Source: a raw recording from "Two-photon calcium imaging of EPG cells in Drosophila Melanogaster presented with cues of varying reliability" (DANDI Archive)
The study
The authors image EPG neurons, the head-direction (compass) cells of the Drosophila central complex, in head-fixed flies walking on an air-supported ball, and ask how cue reliability shapes the head-direction signal and how cues are combined and learned.

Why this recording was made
It is one of many across flies and cue conditions. Here a bright stripe is the only direction cue, in closed loop (it moves with the fly's own turns), before a block pairing stripe and wind. Adult female, fly 43, 60D05/GCaMP7f; GCaMP7f brightens with calcium, a proxy for activity. The protocerebral bridge runs across the frame; each half maps the full circle of directions. Top panel: fluorescence, mean of 12 planes, so depth is lost. Bottom: rise above each pixel's 20th percentile in this clip; constant signal is removed and leftover brain movement can show. Three volumes are averaged per frame, about 0.33 s apart, 0 to 59.49 s; rigid in-plane motion correction, smoothing, fixed contrast. Scale not recorded; view rotated, perhaps mirrored. Recorded heading: nearly constant from about 4.5 to 18 s, then to about -147 degrees by 24 s, then back unevenly to about +105 near 50 s; which sign is left or right is not stated. The excerpt had the most turning of three random ones.

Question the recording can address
Where along the bridge is EPG activity, and how, if at all, does it relate to the fly's heading?

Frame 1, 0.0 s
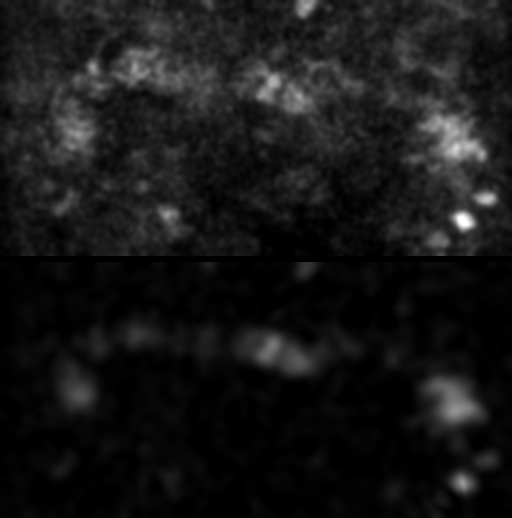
The EPG neurons are the fly's compass cells. From other work, each takes input in one wedge of the ellipsoid body and sends an axon to one glomerulus of the protocerebral bridge. Recurrent excitation and broad inhibition keep one group of neighbouring directions active, a "bump". Self-motion signals shift it as the fly turns, while visual inputs anchor it to landmarks. Because each bridge half carries its own copy of the circle, one bump in the ring should appear as one active zone per half. Here the only directional cue is a stripe that moves with the fly's turns, so the recording tests whether these zones travel along the bridge with heading before wind is paired with it.

At the start, EPG axons are most active near the middle of the bridge and at its two outer ends, the far end opposite the weaker one being strongest, with little calcium rise between. That need not mean several headings: the innermost and outermost glomeruli of each half represent neighbouring directions, so one bump spanning that wrap point would look like this. The patch on the weaker half's upper arch is mostly constant fluorescence, since it nearly vanishes in the rise panel. The compact spots below the stronger end are probably cell bodies. One frame cannot show heading tracking.

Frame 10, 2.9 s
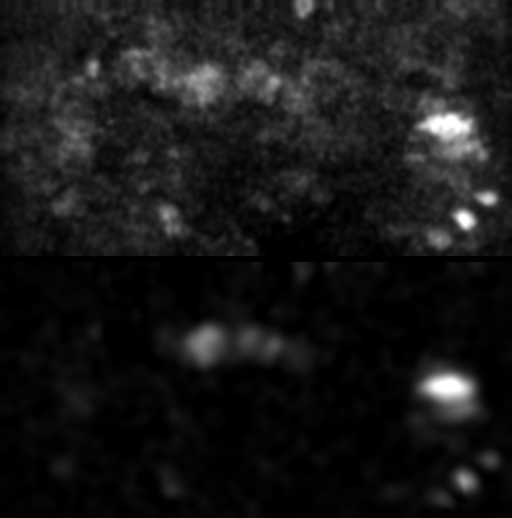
The EPG bump nearly holds still for about 2 s, then between 2.0 and 2.6 s shifts along the bridge by roughly one glomerulus. In the weaker half, axons just outward of the midline become active as that half's outer end falls nearly silent. In the stronger half, activity moves inward from the outer tip and brightens sharply, while the midline signal dims without vanishing. Both zones thus step in the same direction across the bridge, as expected if they are two copies of one bump leaving the wrap point, which supports the earlier reading over several separate headings.

A turn is only part of the cause. Recorded heading rises from 1 degree at 1.5 s to 18 degrees at 3.0 s, while the bump moves by about 60 degrees between 2.0 and 2.9 s. Self-motion neurons could supply the smaller shift; the excess means the offset between bump and heading changed, perhaps because visual input from the stripe pulled the bump to a new place. The brightening suggests stronger firing in those axons, though why it is so unequal between halves is unclear.

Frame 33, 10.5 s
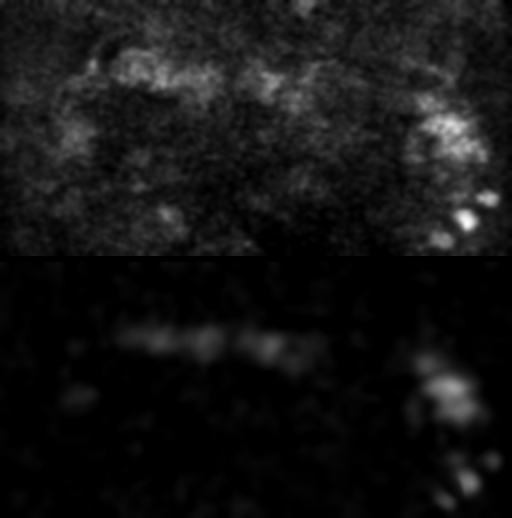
The EPG bump keeps its place but weakens and widens. Until about 6.5 s it stays concentrated: the same glomerulus dominates in the stronger half, with only slight spread inward there and outward in the weaker half. Between 6.5 and 7.8 s that peak drops sharply, while axons on both sides of it carry a larger share of the activity. The weaker half now shows a low chain of active glomeruli from near the midline onto its upper arch, so that patch is not purely constant signal. This state persists to 10.5 s.

The strongest site barely moves, and recorded heading stays at 22-23 degrees from 4.5 s. The profile therefore changes without a change in heading, and about 2 s after turning stops. Probably the fly is standing still: in other work, bump amplitude varies with turning speed (PMC5440168), and in this fly's wind-only recording the zones almost vanish during long steady heading. Weaker visual drive could also do this, and walking speed is not given. A focus shift is less likely because the putative cell bodies stay bright.

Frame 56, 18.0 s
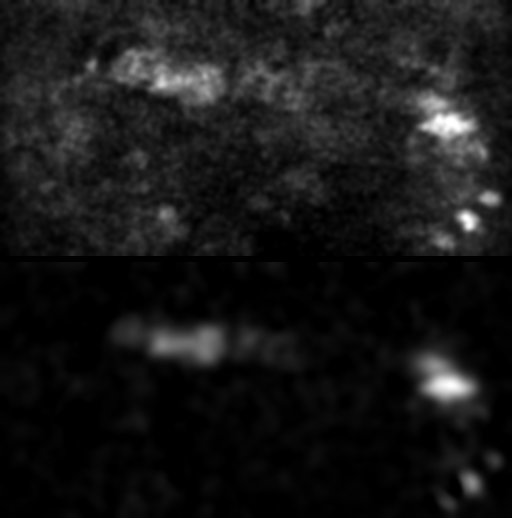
The EPG bump stays weak and broad for most of this interval, then regains a sharp peak between 16.7 and 18.0 s. In the stronger half, the long-dominant glomerulus brightens strongly with its inward neighbour, while the glomerulus outward of it fades. In the weaker half, axons just outward of the midline strengthen, while the stronger half's innermost axons and the weaker half's outer end dim. Activity is thus redistributed in the same direction across both copies, with the main peak still near its earlier place, so the network kept its direction estimate through the weak phase.

The sharpening comes as the recorded heading is about to leave its plateau. This fits the fly starting to walk or turn, with self-motion input raising EPG firing and recurrent excitation and inhibition narrowing the bump, and modestly favours the standing-still explanation for the earlier weakening. Walking speed is still needed to test it. The putative cell bodies do not brighten comparably, arguing against a global brightness change.

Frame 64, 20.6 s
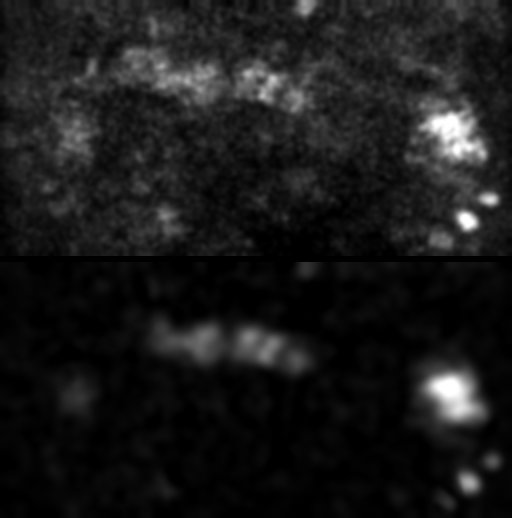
The EPG bump begins to travel, rocking once before moving on. By 19.0 s activity in the stronger half spreads outward from the dominant glomerulus, and that half's innermost axons brighten. By 19.6 s both changes reverse: the inward neighbour of the dominant glomerulus returns and the weaker half's inner axons strengthen. Between 19.6 and 20.3 s the bump swings outward again, and by 20.6 s the stronger half's two outermost active glomeruli and its innermost axons are bright, while the weaker half's outer end faintly reappears.

Activity leaving one end of each half while appearing at its other end is what one bump crossing the wrap point should do, supporting the ring reading. Its net direction is opposite to the step at 2.0-2.6 s.

Turning signals and the moving stripe probably drive this. Recorded heading first rises from 21 to 32 degrees between 18.0 and 19.5 s, then falls to -31 by 21.0 s, so the forward swing at 19.6 s and the travel after it match real turns in sign. The backward swing at 19.0 s has no counterpart in a heading sampled every 1.5 s, so it may be a brief turn or network drift.

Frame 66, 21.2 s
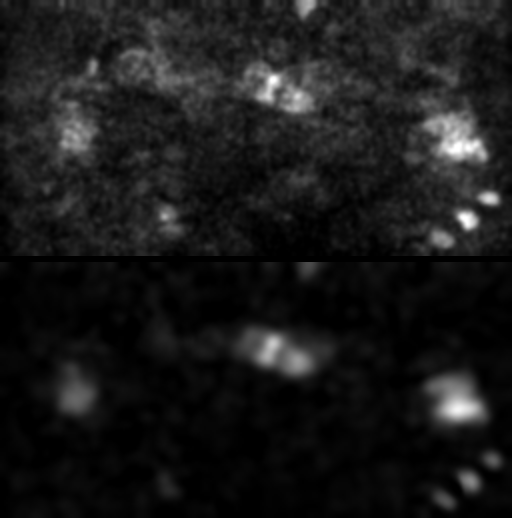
The EPG bump keeps travelling in the direction it took at 20.6 s, now without rocking back, and shifts by up to about one glomerulus in 0.6 s. In the stronger half, the long-dominant glomerulus fades while its outward neighbour holds its activity and becomes that end's peak by 21.2 s. That half's inner axons brighten, and their activity spreads away from the midline. In the weaker half, the axons just outward of the midline fall nearly silent as the outer end strengthens.

Because both copies change together, with losses at some sites matched by gains at others, a moving bump explains this better than a general change in brightness. Probably turn signals excite the EPG cells ahead while shared inhibition quiets those behind. Lingering GCaMP7f calcium signal could make the trailing edge look wider than the firing itself.

The speed roughly fits tracking: the bump moves about 40 degrees here, near 60 degrees per second, while recorded heading is falling at about 40 to 50 degrees per second.

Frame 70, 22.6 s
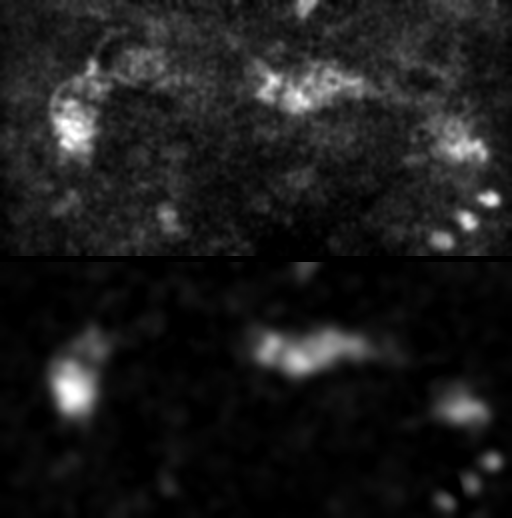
The EPG bump keeps moving the same way and is now largely across the wrap point. In the previously weaker half, the outermost axons brighten steeply from 21.2 to 21.9 s and become the strongest site in the bridge, and by 22.6 s activity reaches their inward neighbours. In the other half, activity spreads outward from the midline over a few glomeruli while the outer end fades, most clearly after 22.2 s.

The leading edge thus gains before the trailing edge loses, leaving the bump temporarily wide. Probably turn signals recruit the next EPG cells before inhibition silences those behind, though slow GCaMP7f decay could produce the same lag. The putative cell bodies do not brighten alike, so a focus or gain change is unlikely.

The earlier "weaker half" label was wrong as a fixed property: which half's peak dominates changes as the bump moves. The direction has held since 20.6 s, within the 18-24 s heading change, as tracking predicts.

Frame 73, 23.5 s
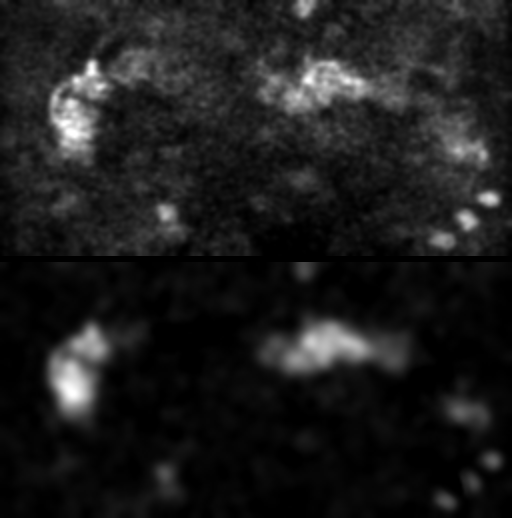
The EPG bump takes one more step in the same direction, then slows. Most of the shift occurs between 22.6 and 22.9 s: in the half that was stronger at the start, the peak near the midline moves outward and a new, weaker site lights up beyond it, while the outer end dims. In the other half, the outermost axons stay brightest, but their inward neighbour strengthens. From 22.9 to 23.5 s these sites hardly move; activity behind the bump, beside the midline and at the fading outer end, drains further.

Both copies have thus largely left the wrap point, and activity is again concentrating into one main zone per half. Inhibition probably quiets the trailing EPG cells, with residual calcium making their loss look slower. The slowing fits a turn nearing its end: recorded heading falls at about 50 degrees per second between 21.0 and 22.5 s, but at half that rate between 22.5 and 24.0 s, when it reaches -147 degrees.

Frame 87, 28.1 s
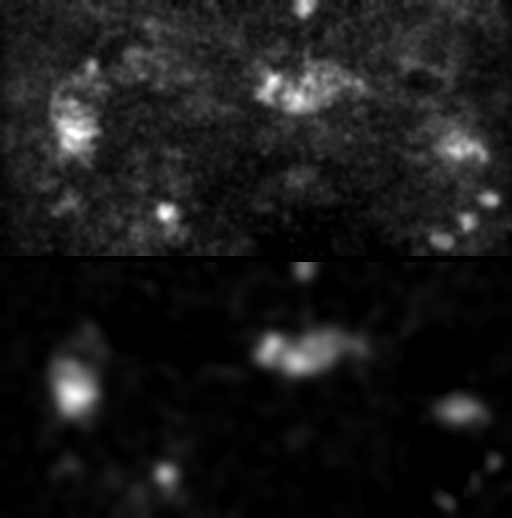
The EPG bump first holds its place, then reverses and heads back into the wrap point. From 23.5 to about 26.5 s the active sites barely move, apart from a slight outward shift near 24.2 s, and their peaks weaken modestly. By 27.5 s, and further by 28.1 s, the half that was stronger at the start loses activity away from the midline while its outer end reappears. Axons beside the midline brighten, and in the other half the inward neighbour of the outermost site fades, leaving the outer end as the peak.

Both copies thus step the way they did at 2.0-2.6 s. Recorded heading does the same: it changes by only 3 degrees between 25.5 and 27.0 s, then climbs 37 degrees by 28.5 s, while the bump moves back by about 40 degrees. The hold was therefore a pause in turning, and opposite turn signals, with the stripe moving back, probably drive the reversal.

One putative cell body brightens while those near the opposite end dim, so these bodies are an imperfect steady reference, perhaps because each follows its own cell's activity.

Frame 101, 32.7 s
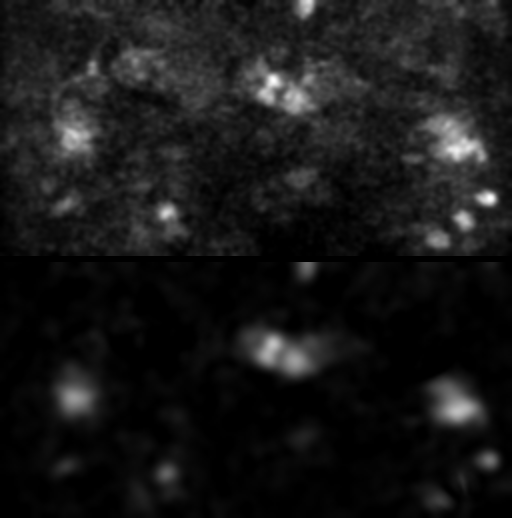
The EPG bump pauses, then continues its reversal back across the wrap point. From 28.1 to 29.7 s the active glomeruli hardly change. From about 30.4 s, and fastest between 31.1 and 32.0 s, the half that was stronger at the start regains its outer end, which spreads inward and becomes the brightest outer zone, while its activity outward from the midline drains. The axons beside the midline hold up better than their neighbours as the other half's outer end fades, though it is not yet silent.

These paired gains and losses retrace the 20.6-23.5 s journey more slowly, as expected if opposite turn signals and the returning stripe drive one bump. The heading trace supports this: it changes by only 4 degrees between 28.5 and 30.0 s, matching the pause, then rises by 14 degrees to 31.5 s.

The putative cell body near the rising end brightens while one near the fading end dims, supporting the idea that bodies follow their own cells' activity, although slight brain movement may contribute.

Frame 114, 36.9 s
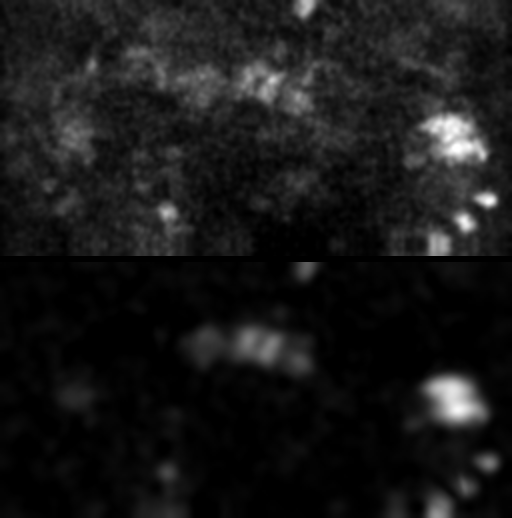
The EPG bump continues its reversal and now largely leaves the wrap point on the side it occupied during the early plateau. It advances slightly by 34.0 s and holds until 34.6 s, steps forward by about 35.0 s, slips part of the way back by 35.6 s, then moves clearly on by 36.9 s. In the half that was stronger at the start, the outer end brightens and its activity grows inward, while the innermost axons fade. In the other half, the outer end nearly falls silent as a new, weaker site appears outward of the midline group.

The paired changes again fit one bump in two copies, probably driven by turn signals and the stripe, as recorded heading rises from about -85 to -35 degrees. The map is repeatable but not fixed. Much the same sites were active at 20.9 s, when the fly faced about -27 degrees, and at 2.3 s, when it faced about 9 degrees; the offset between bump and heading has therefore differed by roughly one glomerulus since the start. The halves remain very unequal, so peak brightness alone is a poor readout of direction. The brightening body at the imaging edge is unreliable because ringing artefacts appear there.

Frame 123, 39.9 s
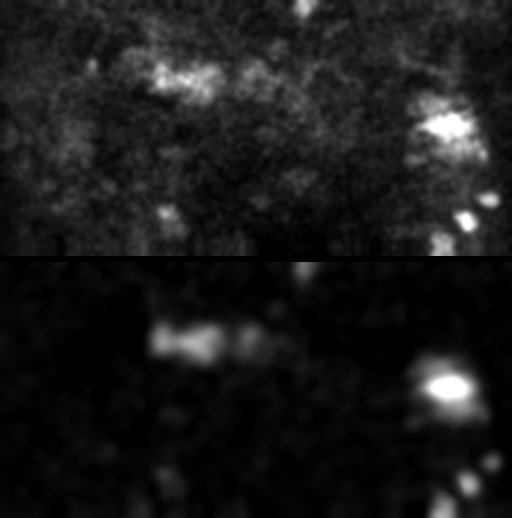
The EPG bump clears the wrap point and moves deeper into the circle in two steps. It holds until 37.9 s, apart from a faint flicker at the far outer end. By 38.6 s, in the half that was stronger at the start, the peak shifts from the outer tip to its inward neighbour, while in the other half activity spreads outward from the midline and the outer end falls silent. Little changes until 39.2 s. By 39.9 s activity has advanced again in both halves, reaching a new site farther from the midline in one and a weak new inward site in the other, as the innermost axons drain.

Each half now holds essentially one active zone, the pattern expected of one bump away from the wrap point. The direction matches the uneven heading return, so turn signals and the returning stripe probably drive these steps. The pauses may be pauses in turning. One putative cell body brightens as its outermost neighbour dims, arguing against a global brightness change.

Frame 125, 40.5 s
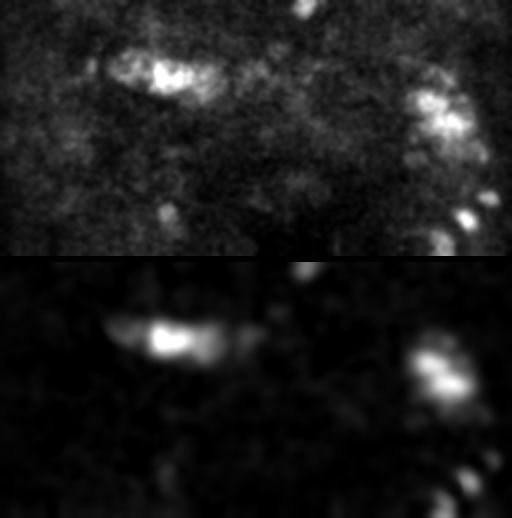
The EPG bump keeps advancing in the same direction, now without a pause, by roughly half to one glomerulus in 0.6 s. In the half that was stronger at the start, activity passes from the dominant glomerulus to its inward neighbour. The two are about equal by 40.5 s, with a faint site further inward and fading activity outward. In the other half, axons farther from the midline brighten steeply, a weak new site appears beyond them, and those nearest the midline drain.

Gains ahead and losses behind in both copies again fit turn signals pushing one bump. With each glomerulus covering about 45 degrees, this is a brisk shift of some 50 degrees per second. It belongs to a fast phase of the uneven return, because recorded heading climbs by 60 degrees between 39.0 and 40.5 s, about 40 degrees per second.

The two halves now look similarly bright, so their earlier inequality is not fixed. It may depend on which EPG cells are active, on labelling, or on the imaged depth. The putative cell bodies do not brighten, arguing against a global gain change.

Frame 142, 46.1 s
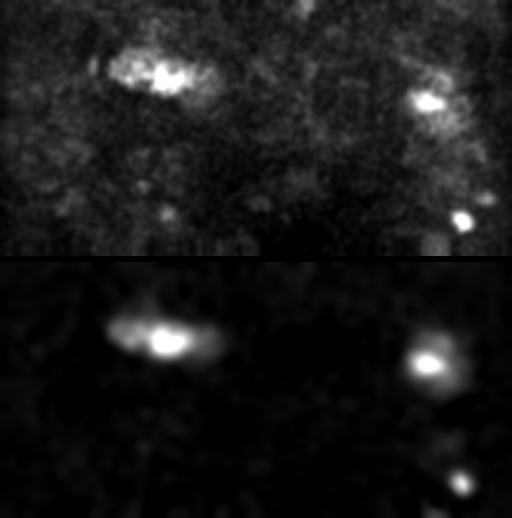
The EPG bump slips back a little, rocks over about one glomerulus, then advances again. By 41.5 s, in the half that was stronger at the start, activity returns to the outward of the two active glomeruli, while the newest site in the other half nearly vanishes. The two glomeruli approach balance from 42.5 s and are about equal near 43.8 s; the outward one leads again at 44.1 s. By 45.1 s its inward neighbour takes over, and by 46.1 s it clearly dominates. In the other half, the site farther from the midline brightens as axons nearer the midline drain.

Most of the fast advance before 40.5 s therefore lasted: the retreat of about 15 degrees by 41.8 s is small beside it. Recorded heading also falls by 13 degrees between 40.5 and 42.0 s, so that retreat is probably a real turn. The later rocking, with 44 and 45 degrees recorded at 43.5 and 45.0 s, is larger than the sampled heading change and could be brief turns or network noise. The final advance fits the rise to 59 degrees at 46.5 s. One putative cell body stays bright while others fade, consistent with different cells gaining and losing drive.

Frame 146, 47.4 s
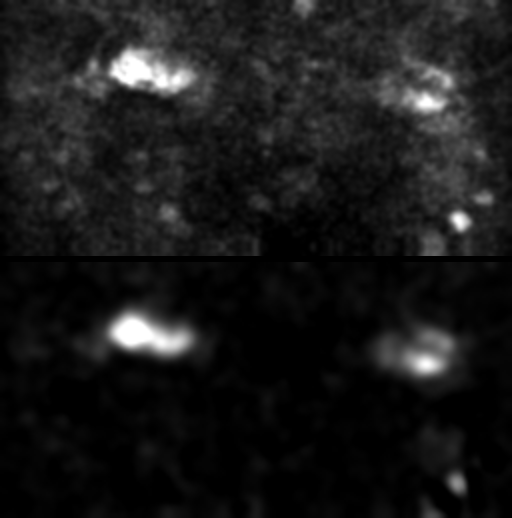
The EPG bump holds for about a second, then advances abruptly in the direction that fits the heading return. From 46.1 to 46.7 s its dominant glomeruli stay put, with a slight lean back toward the trailing side by 46.7 s. That lean is gone by 47.1 s, and most of the shift falls between 47.1 and 47.4 s. In the half that was weaker at the start, the outward neighbour of the dominant glomerulus takes over as the peak, a faint site appears beyond it, and activity nearer the midline drains. In the other half the peak stays in place but dims, as a weak site lights up inward of it and the outward flank fades.

Both copies thus shift together, though one hands over its peak and the other only redistributes activity. A quick turn, through self-motion input and the moving stripe, probably drives this: recorded heading rises from 59 degrees at 46.5 s to 88 degrees at 48.0 s, and the bump moves by a similar amount, about 25 to 35 degrees. The main putative cell body dims slightly, so a general brightness gain is unlikely.

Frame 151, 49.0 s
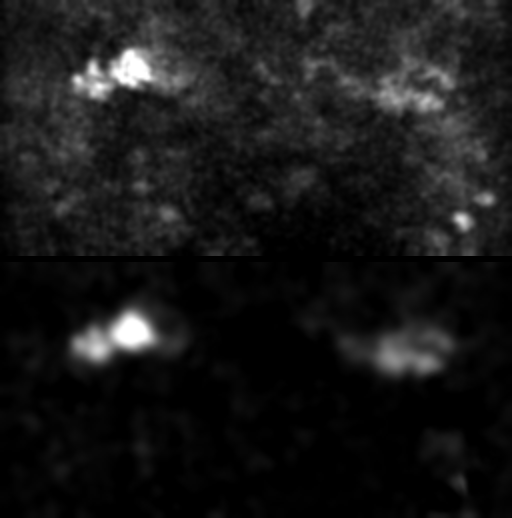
The EPG bump advances further in the direction that fits the heading return, after one brief rock back, so the jump at 47.4 s lasts. At 47.7 s activity leans forward in both halves, at 48.0 s it slips back, and from 48.4 to 49.0 s it moves steadily on. In the half that was weaker at the start, the dominant glomerulus stays the peak while its outward neighbour brightens and the inner one nearly drains. In the other half, the long-dominant glomerulus dims until its inward neighbour matches or slightly exceeds it, and faint activity appears further inward.

Activity thus passes across a peak that barely moves, which means a peak-only readout would miss this shift. Small turns probably contribute, but recorded heading rises only from 88 to 94 degrees between 48.0 and 49.5 s while the bump moves by over 20 degrees, so the match is loose at this scale. One copy is sharp while the other is dim and broad, so the strength and width of the signal still differ between halves. The main putative cell body dims with the draining glomeruli, perhaps because it belongs to one of them.

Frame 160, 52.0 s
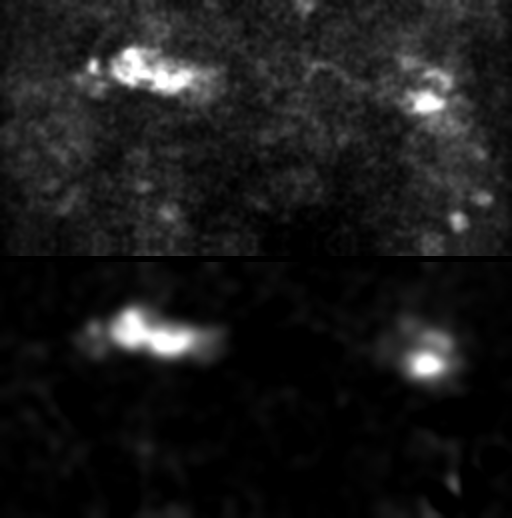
The EPG bump wavers, reaches its furthest advance of the return at about 50.3-50.7 s, then reverses. At 49.7 s it slips back; by 50.3 s, in the half that was weaker at the start, the peak's outward neighbour is bright and its inward neighbour nearly silent, while the other half's zone is dim and spread inward. A small retreat by 51.0 s grows through 51.6 s and is fastest by 52.0 s. The first half's inward neighbour then matches the peak, with a fainter site beyond it, and the other half's activity concentrates back outward.

Recorded heading reverses at the same time, from 105 degrees at 51.0 s to 74 degrees at 52.5 s, which supports tracking. Opposite turn signals and the stripe probably drive the retreat, which has largely undone the 47.4 s jump. The bump swings back by about 55 degrees, more than the sampled heading does, so the match is in timing and sign rather than size.

The second half's zone sharpens whenever the bump retreats, suggesting its brightness depends partly on which glomeruli are active. The main putative cell body does not brighten as those near the retreating bump's front recover, weakening the proposed link between them.

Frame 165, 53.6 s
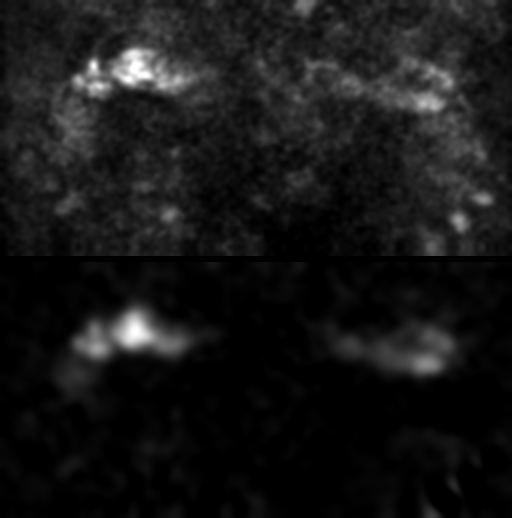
The EPG bump turns round again and moves forward, while also weakening and widening. It holds until 52.3 s, then shifts steadily through 53.6 s. In the half that was weaker at the start, the peak glomerulus keeps its place but dims, its inward neighbour drains, and its outward neighbour brightens, with a faint site appearing beyond. In the other half, the outer zone loses its sharp peak and low activity spreads inward toward the midline.

The paired redistribution fits one bump moving under renewed turn signals, and recorded heading does turn round, from 74 degrees at 52.5 s to 88 degrees at 54.0 s. The loss of amplitude looks like the weak, broad state at 6.5-10.5 s, but the fly is turning now and was not then. A handover between glomeruli of unequal brightness, or a brief disagreement between self-motion and visual inputs, could explain it better than standing still. The brightest putative cell bodies stay fairly steady, which argues against a focus change.

The retreat by 52.0 s was therefore brief, and both it and this reversal follow heading in sign.

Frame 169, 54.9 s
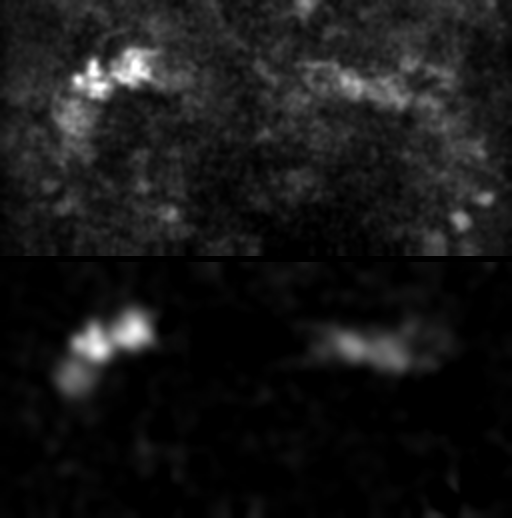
The EPG bump keeps moving forward and narrows again at its new place. In the half that was weaker at the start, the glomerulus inward of the peak drains steadily and is nearly silent by 54.6 s, while the outward neighbour brightens to nearly match the peak and the site beyond it becomes distinct. In the other half, the outer zone fades to a low, even chain at 54.3 s. By 54.6 s activity re-forms on glomeruli closer to the midline, and movement then slows.

Turn signals probably drive this shift, with inhibition silencing the trailing EPG cells, as recorded heading rises from 88 degrees at 54.0 s toward 107 at 55.5 s. The weak, broad profile at 53.6 s now looks like a handover between glomeruli more than a cue conflict.

The bump is at least as far along as at 50.3 s, with heading again close to 100 degrees. Similar headings thus bring back similar sites, and any extra advance of the bump is small.

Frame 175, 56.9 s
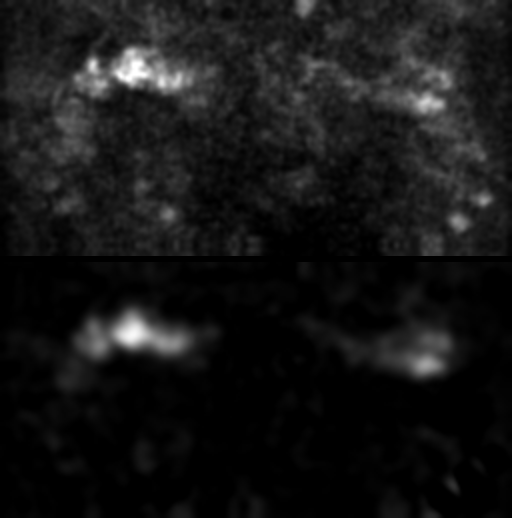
The EPG bump holds for about a second, then reverses and steps back by roughly one glomerulus. Until 55.9 s the active sites stay put and dim slightly. From 56.2 s, in the half that was weaker at the start, the peak glomerulus brightens. Its inward neighbour then lights up at 56.5 s and is strong by 56.9 s, while the outermost site nearly drains. In the other half, the low chain near the midline fades as activity gathers farther outward.

Opposite turn signals and the returning stripe probably drive this retreat: recorded heading falls from 107 degrees at 55.5 s to 68 degrees at 57.0 s, close to the bump's shift of about 50 degrees, so network drift is not needed. Activity passes between fixed glomeruli and the putative cell bodies barely move, so brain movement is an unlikely cause.

The second half's zone sharpens on retreat, as at 52.0 s, which supports its brightness depending on which glomeruli are active. The further advance at 54.9 s was therefore brief, and the bump has since 47 s wandered over a limited range rather than circling on.

